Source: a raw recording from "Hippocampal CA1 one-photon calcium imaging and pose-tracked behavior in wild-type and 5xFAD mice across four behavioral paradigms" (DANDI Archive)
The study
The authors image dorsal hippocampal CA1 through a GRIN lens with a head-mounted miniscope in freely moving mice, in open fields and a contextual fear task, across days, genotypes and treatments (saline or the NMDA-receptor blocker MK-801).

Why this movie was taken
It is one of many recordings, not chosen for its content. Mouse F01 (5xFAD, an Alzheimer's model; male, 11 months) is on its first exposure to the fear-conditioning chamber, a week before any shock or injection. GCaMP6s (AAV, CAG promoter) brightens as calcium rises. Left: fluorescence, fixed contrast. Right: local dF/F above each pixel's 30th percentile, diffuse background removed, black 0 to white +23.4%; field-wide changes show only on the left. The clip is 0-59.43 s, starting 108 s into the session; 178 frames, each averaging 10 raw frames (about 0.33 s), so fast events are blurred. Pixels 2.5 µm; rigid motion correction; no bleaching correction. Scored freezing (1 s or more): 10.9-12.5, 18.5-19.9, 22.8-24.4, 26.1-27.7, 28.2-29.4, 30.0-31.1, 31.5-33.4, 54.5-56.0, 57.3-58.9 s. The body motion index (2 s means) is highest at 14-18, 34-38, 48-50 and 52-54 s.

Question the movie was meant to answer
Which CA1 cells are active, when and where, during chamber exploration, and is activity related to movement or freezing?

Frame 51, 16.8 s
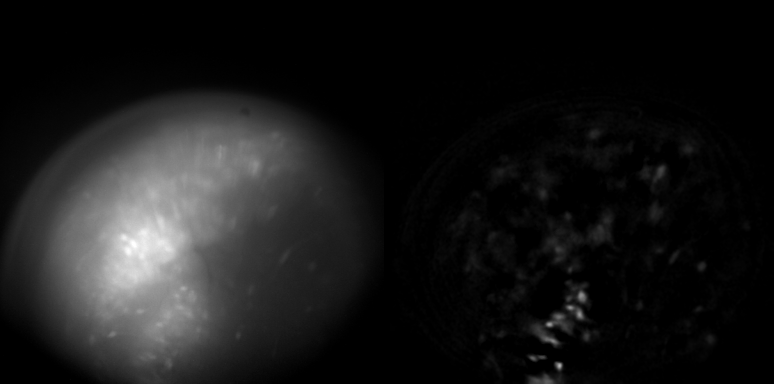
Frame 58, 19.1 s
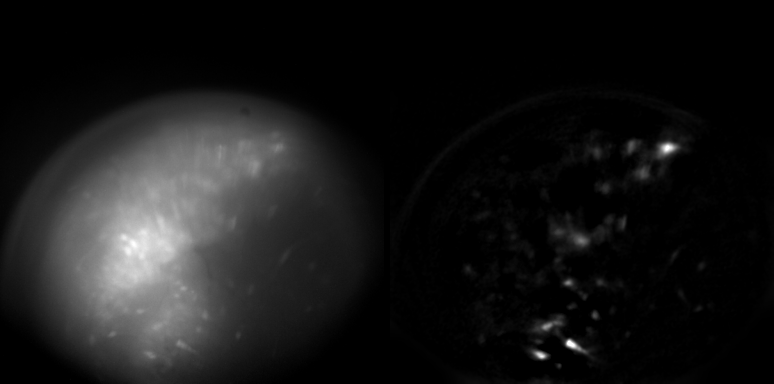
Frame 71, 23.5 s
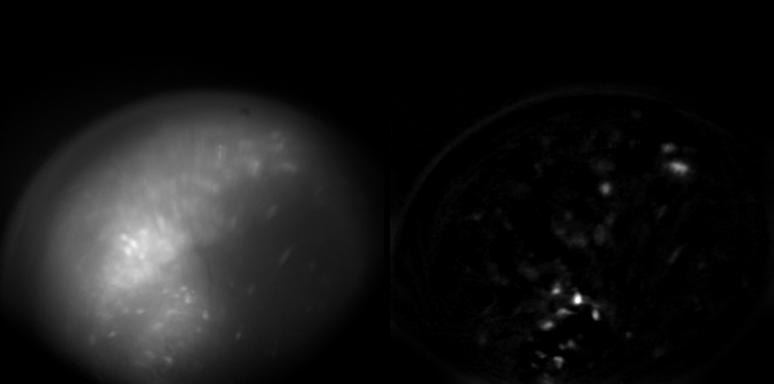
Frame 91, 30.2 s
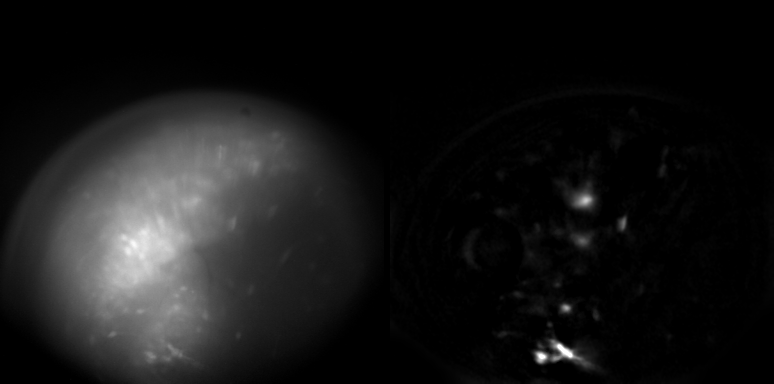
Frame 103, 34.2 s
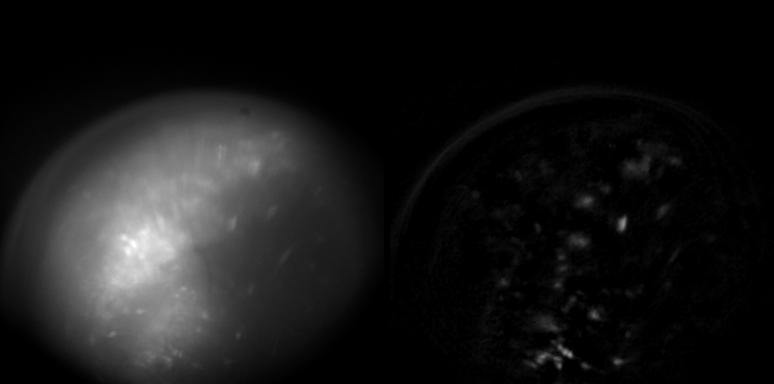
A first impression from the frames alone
A large ring-shaped cell seems to follow the behavioural state for seconds at a time instead of firing in bursts. Seen: the same ring with the same tail is faint at 13.4 s, clear at 15.1 s as movement rises, present to 18.5 s and weaker by 19-20 s. It is visible again around 22-23 s and 37-39 s, and strong from 42 to 49 s. At its place there is little or nothing at 0-10 s, 11.8 s (freeze), 25-34 s (clustered freezes) or 55-59 s (last freezes). At 51-52 s the shape there is more lobed, so another source may join. The earlier notes described it only from 42 s. It never shows the sharp onset of its neighbours, including the elongated cell beside it, and it looks broader than most bursting bodies. Inference: a movement-modulated interneuron with nucleus-excluded GCaMP, or an astrocyte responding slowly to arousal; the CAG promoter allows either. Absence in the non-freezing first 10 s means the link is not strict. A multiplicative field-wide brightening or a focus change could also reveal a static, well-filled cell.

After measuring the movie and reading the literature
Ring-shaped cell fires in transients, mostly during movement
One large ring-shaped cell in a mouse's hippocampus, found again two weeks later, brightens in abrupt steps that add up and fade over seconds; 12 of its 13 detected steps came at above-median movement and none within a freezing frame, but it is often dark while the mouse moves, so it does not simply follow the behavioural state.

Tests that cut against the state-following claim come first. In the main clip the cell's motion correlation of 0.54 falls to 0.15 once whole-field brightness is held constant. Its level does not differ reliably between freezing and other times (p=0.17), and it does not rise when freezing ends (4 of 8 bouts; 3 of 12 in the later session). It falls at freezing onset in 8 of 9 bouts (p=0.01), but not when the overlapping left lobe is limited (p=0.18) or in the later session (p=0.59). Whole-session, position and cell-type tests could not be run.

What is seen is one real cell. A hollow oval of about 12 x 22 pixels with one process stands out in raw fluorescence. Its on and off periods match the reader's. But it does not lack sharp onsets: nine rises exceed 1.5% within a second, and at 41.3 s it goes from absent to fully outlined in about three frames. Most measured rise times, 0.55-0.8 s, are close to the elongated neighbour's 0.45-0.66 s, and its steepness is at the median of 69 sources. What is unusual is persistence: transients that add up, apparent decays of 2-6 s, and a high duty cycle. Averaging to 0.34 s per frame softens onsets and helps the plateau look; it could not create the steps.

Movement does matter to some degree. Of 13 steep rises across two sessions, 12 fell at above-median motion and none in a freezing frame (9 main, p below 1 in 177 shifts; 4 later, p=0.068). One of the main nine, near 52 s, is largely another source, and at least five coincide with background brightening. The same cell is recognisable two weeks later, with motion correlation 0.64 and partial 0.60, 0.37 and 0.48 after the first 10 s. Gain, shift and sharpness together explain half the variance, and the largest rise occurs as the background falls, so a static cell revealed by optics is unlikely.

I infer a neuron, because soma and process rise together at zero lag, and put an interneuron at about 60%; a pyramidal cell tuned to place or action is the main rival. The nearest paper opened, PMC6428725, already shows CA1 interneuron somata and proximal dendrites more active in locomotion and still active in immobility. What is left is one unidentified example, re-found in one mouse. The record mentions no such cell and no dataset paper was found. Cause and cell type are untested. This is an ordinary finding.

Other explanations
1. Pyramidal neuron (possibly displaced) tuned to place or an action, matching movement by chance: about 25%. FOR: clear transients; 60-s clips; position not available to me. AGAINST: high duty cycle; same sign of motion link in two sessions.
2. Astrocyte responding to arousal: about 10%. FOR: CAG promoter; slow decay; CA1 astrocyte signals rise in locomotion. AGAINST: sub-second rises, soma and process at zero lag (cortical astrocytes: processes first, abstract only), repeats within seconds. Not excluded without a marker.
3. Field-wide gain, focus or brain shift revealing a static cell: about 5%. FOR: field brightness explains 43% of variance, and at least 5 of 9 rises coincide with background rises. AGAINST: a ratio to the local annulus cancels pure gain; shift explains 12%, shift plus field plus sharpness 51%; the largest rise (+4.6%) comes as the background falls 1.6%; hollow cell, not an edge pair.
4. Overlapping sources: true in part. A left lobe mixes into the ring, and in 702 a thin process running past the ring is partly independent, so the tail might partly belong to another neuron. Vessel-wall signal: dark vessels run below-left, no matching dark edge seen.

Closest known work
Nearest: PMC6428725 (opened): CA1 oriens/alveus interneurons, larger soma and proximal-dendrite transients in locomotion, 6 of 9 somata correlated with speed, activity also in immobility. Same: soma and process together, more in movement, not only then. Differs: identified cells, head-fixed, GCaMP6f, young mice. Left as new: only one unidentified example in a freely moving aged 5xFAD mouse, re-found after two weeks; no new principle.
PMC10808551 (opened, passages): most CA1 PV/SOM interneurons positively speed-modulated; many lack discernible transients. Same direction; differs in identified types.
PMC8893713 (opened, passages): CA1 astrocyte calcium larger in locomotion; precedent for the astrocyte rival.
PMC10278990 (abstract only): cortical astrocytes, process-to-soma spread; differs from the zero lag here.
PMC12405281 (opened, passages): one-photon CA1 in 5xFAD fear conditioning; population burst measures, no such single cell in passages read.

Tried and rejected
Static cell revealed by gain or focus: rejected as full explanation. Slow envelope without bursts: rejected. Strict state follower: rejected (freeze level p=0.17; no rise at freeze ends). Right-panel filter artefact: rejected. Process leading soma: not seen, zero-lag peak 0.86 and 0.82. CORRECTION to my first draft: I had placed the sharp 46.7-47.7 s rise of 702 in a freezing bout and taken it as counter-evidence; its steepest frame (47.34 s) falls in the 0.5-s gap between two bouts. First NMF call failed on a library argument, redone. The event model (88-92% of variance) used 20-26 free events, so its fit is weak evidence for spiking-like events; the same model fits the neighbour 86-87% with 10-11. Processing: averaging 10 raw frames to 0.34 s blurs onsets and would make rises look slower, not sharper; it cannot create the steps or ring, but does help the 'plateau' look. Percentile baseline and fixed scale of the right panel hide weak signals; the ratio trace uses the left panel. The 60-s excerpts limit the motion tests most. Not run, data unavailable to me: whole-session trace, frame-rate speed, position, cell-type marker. Event threshold was 1.5% in main, 1.2% in 702.

